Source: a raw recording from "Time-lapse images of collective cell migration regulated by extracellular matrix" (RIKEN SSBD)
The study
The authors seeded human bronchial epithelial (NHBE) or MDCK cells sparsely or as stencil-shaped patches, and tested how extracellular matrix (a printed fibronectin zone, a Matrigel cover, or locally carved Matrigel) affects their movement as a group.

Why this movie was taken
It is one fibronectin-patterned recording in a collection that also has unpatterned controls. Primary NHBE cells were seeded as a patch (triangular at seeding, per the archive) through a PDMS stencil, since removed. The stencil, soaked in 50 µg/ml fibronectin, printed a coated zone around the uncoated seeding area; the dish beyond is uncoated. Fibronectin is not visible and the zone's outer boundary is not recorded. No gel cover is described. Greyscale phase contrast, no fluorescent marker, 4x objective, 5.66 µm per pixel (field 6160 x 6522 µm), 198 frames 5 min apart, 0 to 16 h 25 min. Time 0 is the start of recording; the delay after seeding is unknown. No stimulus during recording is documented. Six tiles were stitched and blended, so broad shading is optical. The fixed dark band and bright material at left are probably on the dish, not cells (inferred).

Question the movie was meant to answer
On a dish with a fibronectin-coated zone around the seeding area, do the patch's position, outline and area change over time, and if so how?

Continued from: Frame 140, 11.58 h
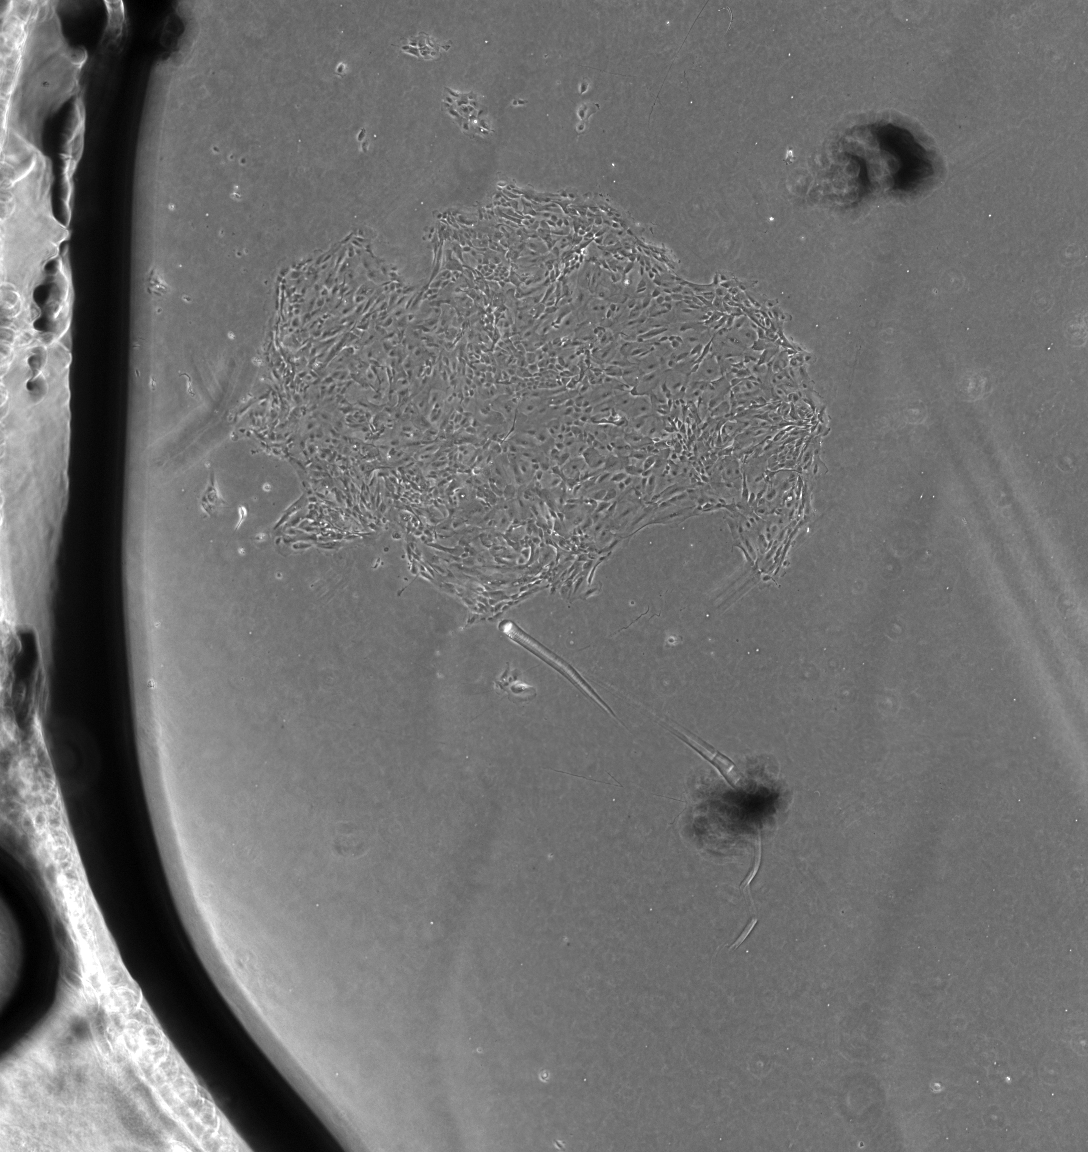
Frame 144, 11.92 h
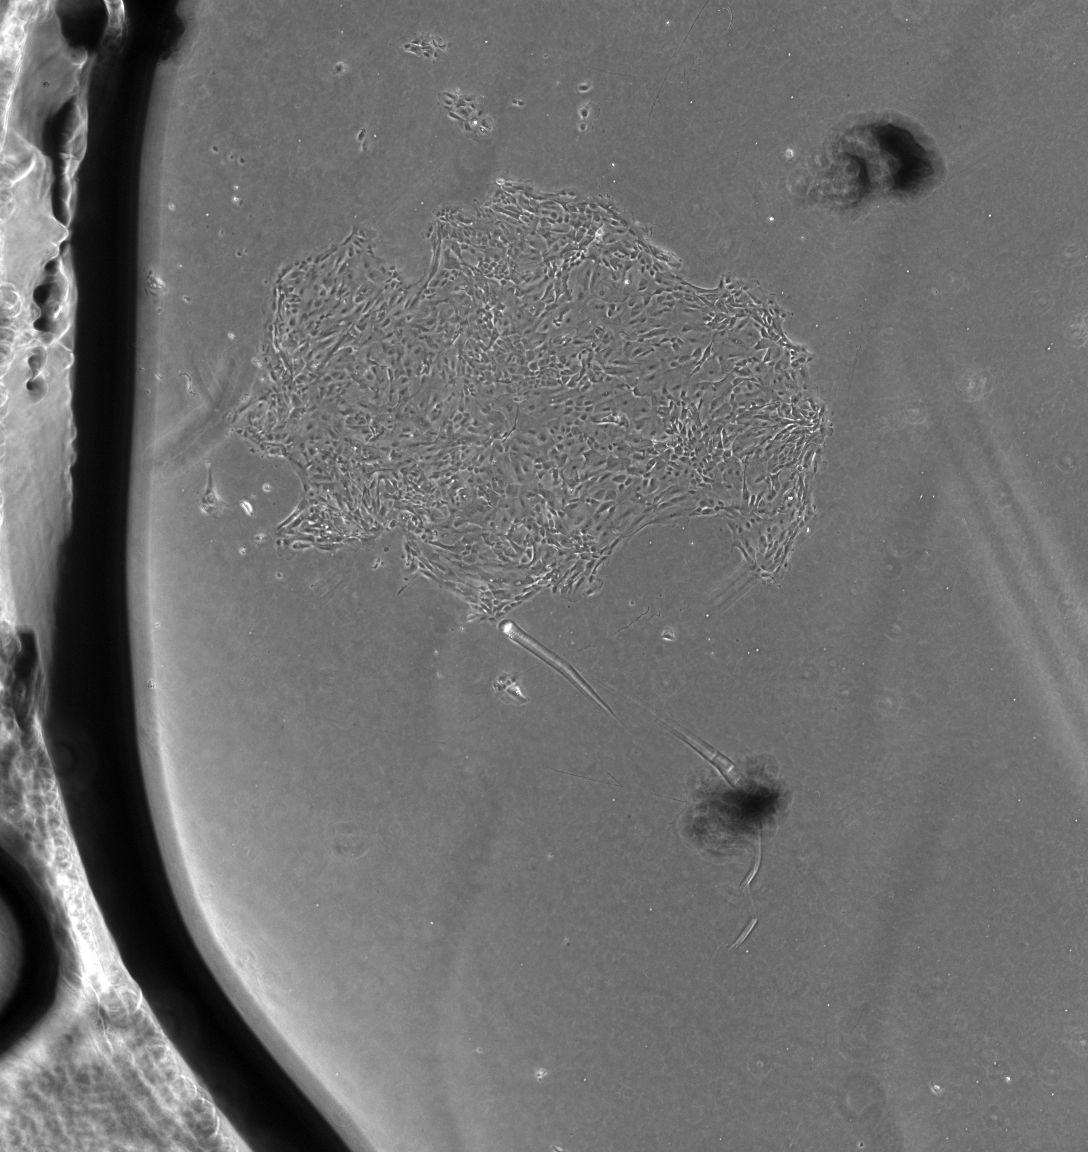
The patch stays mechanically balanced over these 20 minutes, while loosely tied cells contract and reshape. Its lobes, lower arc and overall area hold. The margin facing the strays, beside the star-shaped former island, now shows as a finer, smoother concave line. That could be an edge cell stretched taut by actomyosin between two anchored sides, though a focus change could sharpen it too.

In that notch, the bright stray keeps shortening, from a long curved body to a short, compact one that stays roughly in place. It has probably released more adhesions and is rounding up; division, reattachment or detachment could follow, and none is visible yet. Its neighbour draws in to a narrow base with one thin process, and the group below the patch also becomes more compact. Above the patch, the gap in the pair or small group persists, so a real separation is now likelier than a brief focus change.

None of this moves the patch or tests fibronectin's role.

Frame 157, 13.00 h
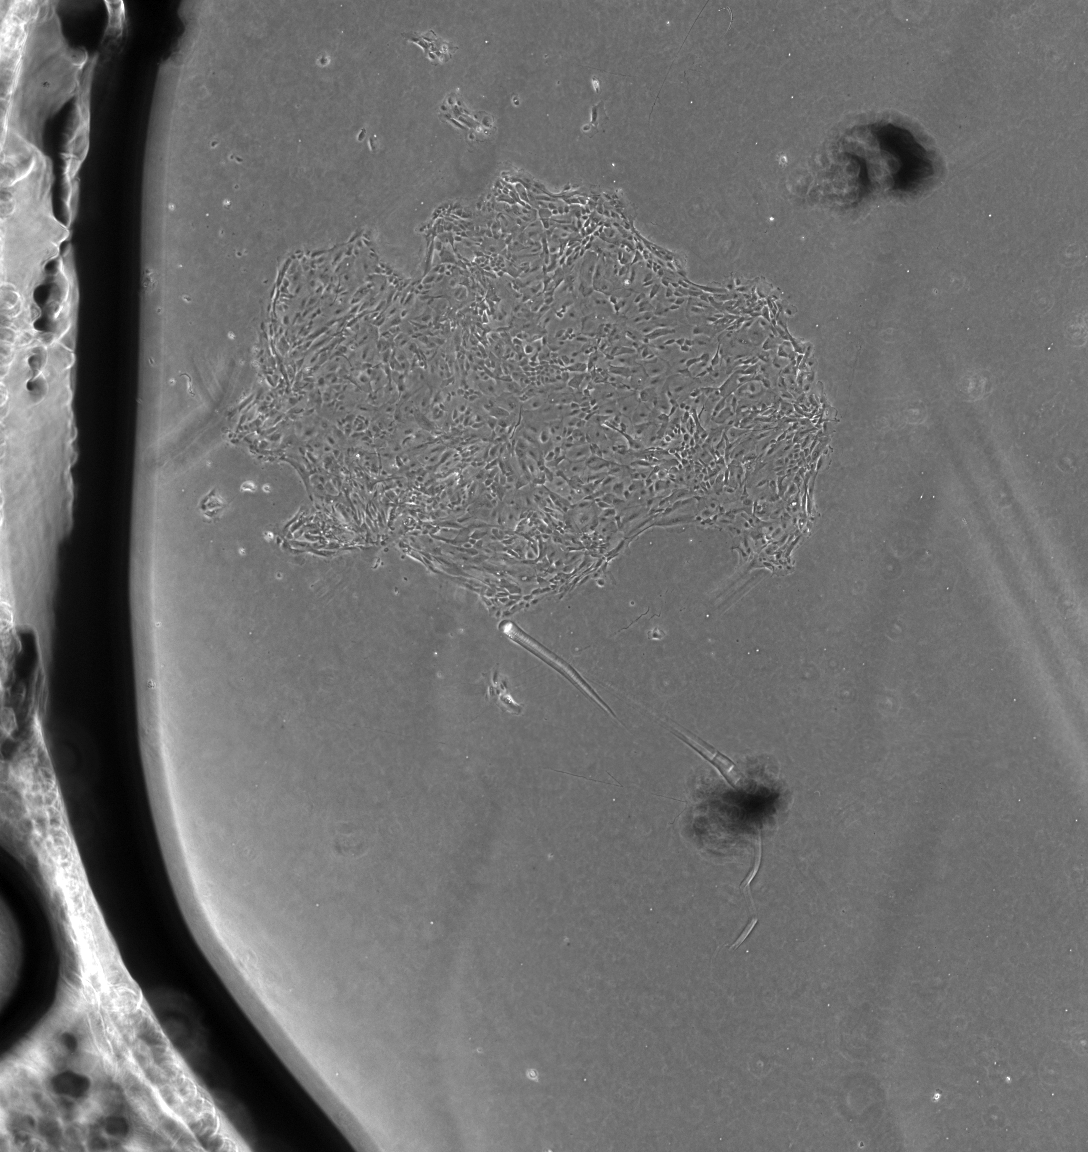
The patch keeps rounding off its outline and widening it, with cells filling hollows as weakly held projections withdraw. The lower arc becomes shallower as its roof advances by up to roughly 100 µm and its horn turns blunter. The notch between the star-shaped former island and the lower lobe fills slightly, while the ragged lower-left margin draws in to a straighter edge. Crawling into the hollows and actomyosin contraction along the margin probably both contribute.

The upper lobe and the left-flank point edge outward by about 50 µm, and the opposite flank also gains. With both sides advancing, area rises by about 3% in just over an hour, which favours spreading over a shift of the whole patch.

Beside the former island, the bright stray re-elongates and crawls roughly 100 µm, ending next to a small round body that has not moved. The pair is therefore the stray and a body that was already there, not two daughters of a division. Its rounding was thus a temporary loss of grip before migration. Its neighbour loses its thin process and broadens, showing that retraction can give way to re-spreading. Fibronectin's role remains unresolved.

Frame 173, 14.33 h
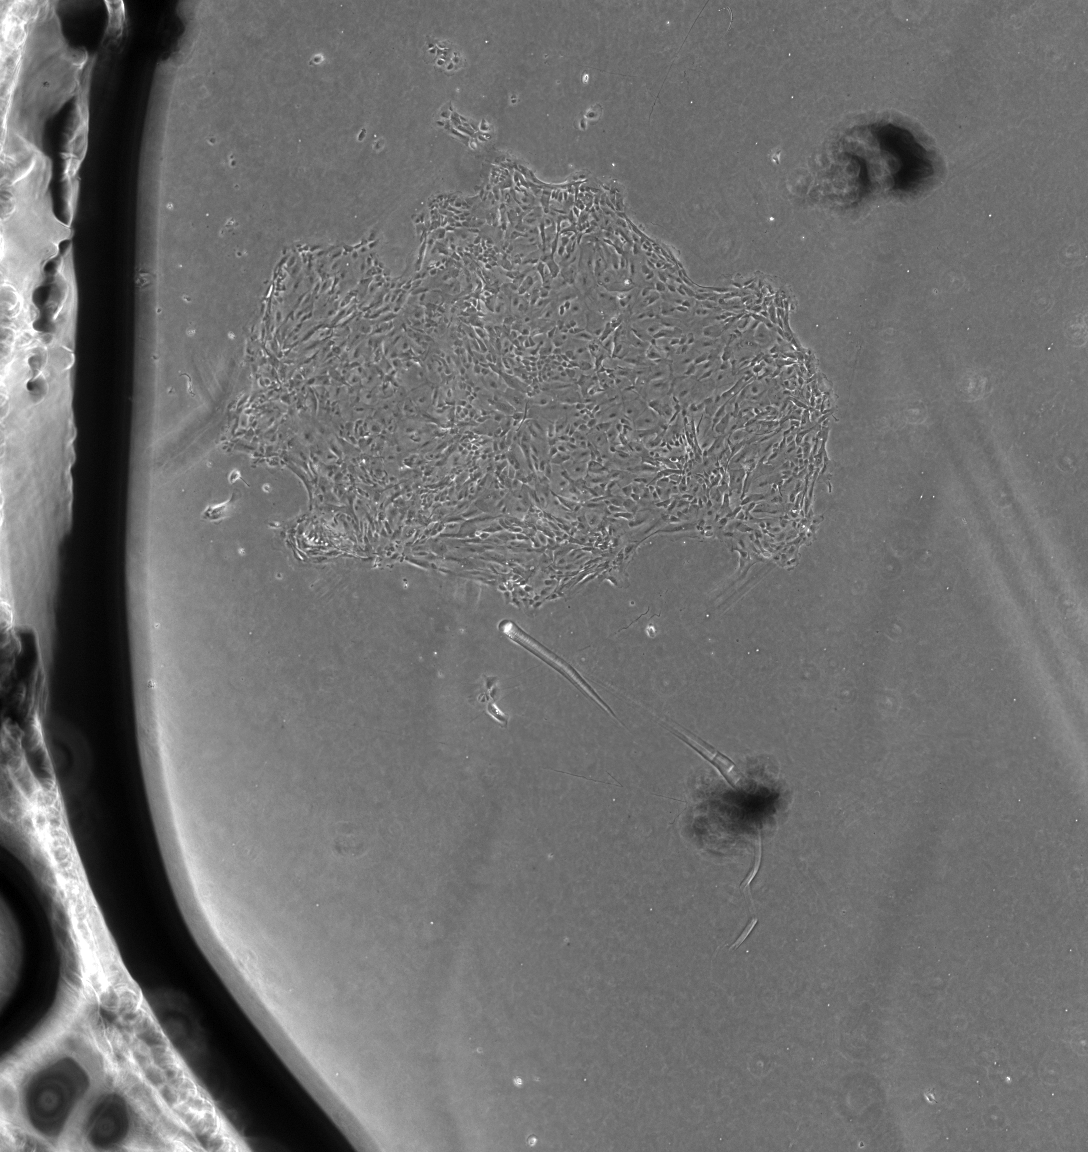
The patch keeps trading narrow points for a smoother, straighter lower edge while it spreads elsewhere. The notch between the star-shaped former island and the lower tip fills, its margin advancing by up to roughly 100 µm, while the flanking points give way: the lower tip blunts by about 60 µm and the former island's outer end draws in by about 80 µm. Bright cells bunch inside that end by 14.33 h, as if it shortened by actomyosin contraction after losing grip, leaving cells crowded and thicker. Long cells lie along the new edge, consistent with tension shared across it.

The upper lobe pushes out by up to 100 µm as the free cluster beyond shifts slightly toward it, narrowing their gap without clear contact. Either chance migration or signalling between them could explain this.

Beside the concave left notch, the compact stray moves away from the stationary round body toward its elongated neighbour, trailing a thin spike, so it is migrating rather than detaching. The lower arc persists. Gains along the upper lobe, right flank and notch outweigh losses at the points, so area rises by about 4%; fibronectin's role remains unresolved.

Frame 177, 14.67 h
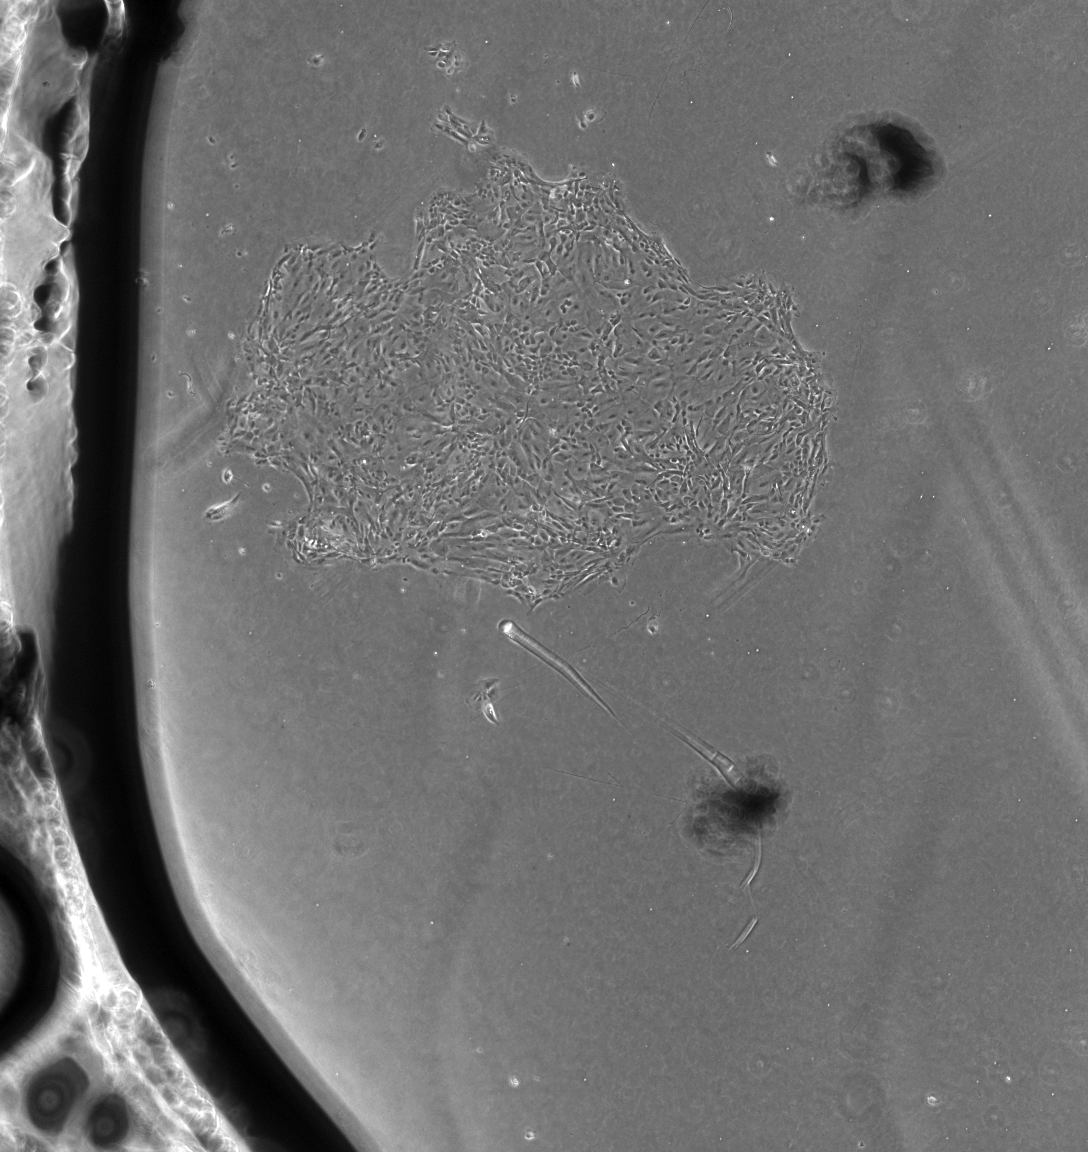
The patch holds its position and area over these 20 minutes, while cells at its points and just beyond it change their grip. At the blunted lower tip, the bright bunched cells spread apart and dim only in part, while one edge cell sends out a short pointed protrusion toward the open dish by 14.5 h. The tip has therefore not simply been smoothed: contraction behind the margin and new protrusion at it go on together. The bright cells at the outer end of the star-shaped former island stay crowded, but a thin, faint protrusion reaches outward there again, so its retraction may be giving way to re-spreading.

Beyond the upper lobe, sheet and free cluster draw closer and the gap narrows to about a cell width or less, with the lobe's thin leading edge reaching toward the cluster. Contact may be starting, but a new junction cannot be resolved. Beside the left notch, the elongated stray becomes more streamlined. None of this isolates fibronectin's role.

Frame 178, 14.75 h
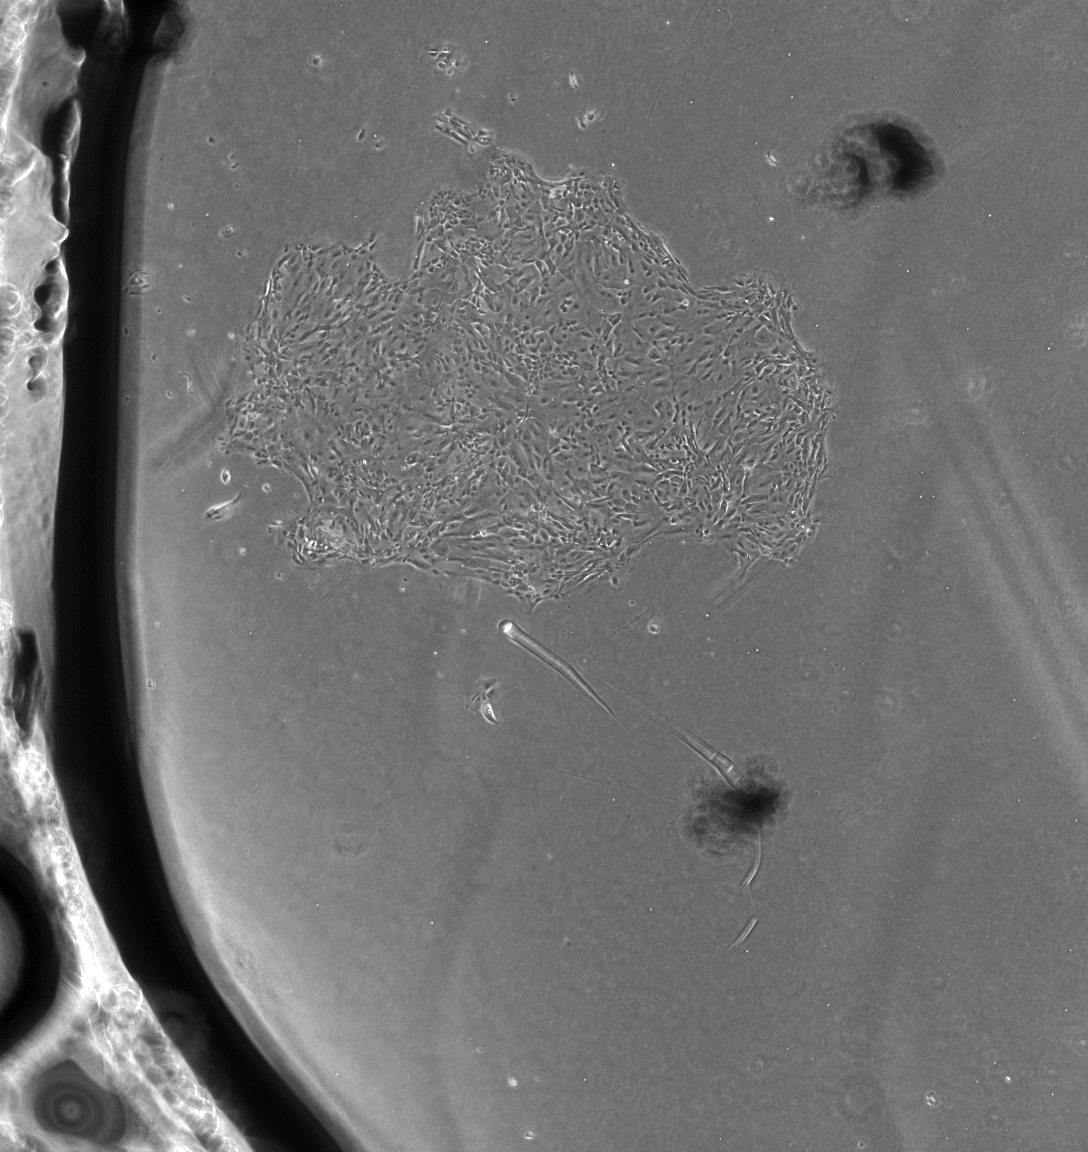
The main sheet does not visibly change over these five minutes. Its lobes, lower arc, concave left notch and newly straightened lower edge all hold their places. This fits a sheet whose margin is balanced between junctional tension and substrate grip, and which gains or loses ground over tens of minutes to hours. The large change is at the dish edge, where the dark band slides away from the patch while both the sheet and the strays beside it stay put, so it is not cell migration.

Loose cells do change. The compact stray beside the left notch loses its thin spike, leaving a small fragment behind, and a peaked cell at the near end of the free cluster flattens down. Both fit stretched processes releasing and recoiling under actomyosin tension within minutes. The crowded bright cells at the outer end of the star-shaped former island remain bunched, and the faint protrusion there persists without clearly lengthening, so re-spreading is possible but not confirmed. The lobe's thin edge and the cluster nearly touch, without proof of contact. This interval adds nothing on area, net movement or fibronectin's role.

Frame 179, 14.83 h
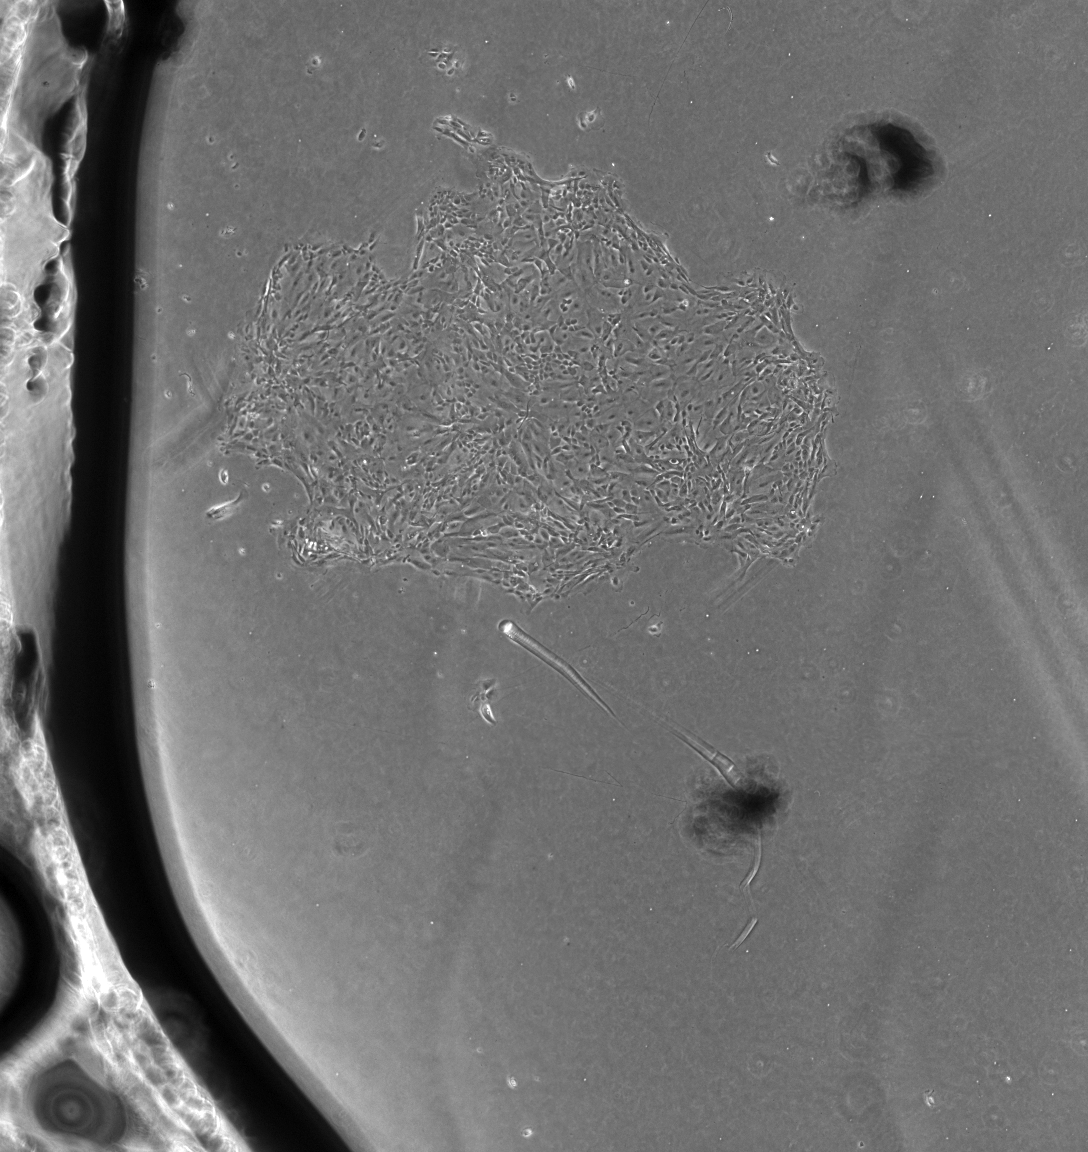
The main sheet again does not visibly change over these five minutes, so its margin is still in balance between junctional tension and grip on the substrate. Its lobes, concave left notch, lower arc and straightened lower edge all hold their places. The dark band at the dish edge now slides back toward the patch, reversing its last move, while the sheet and nearby strays stay still, so it is not carrying or driving the cells.

At the outer end of the star-shaped former island, the crowded cells stay bright and bunched, and the faint protrusion beyond them has not clearly lengthened. Those cells are therefore probably still contracted and thick, with re-spreading unconfirmed. In the free cluster beyond the upper lobe, the cells at the far end draw in and brighten, as if they released their outer adhesions, while the near end comes no closer to the sheet. The elongated stray keeps its thin tail. A new contact is not evident, and fibronectin's role remains untested by this interval.

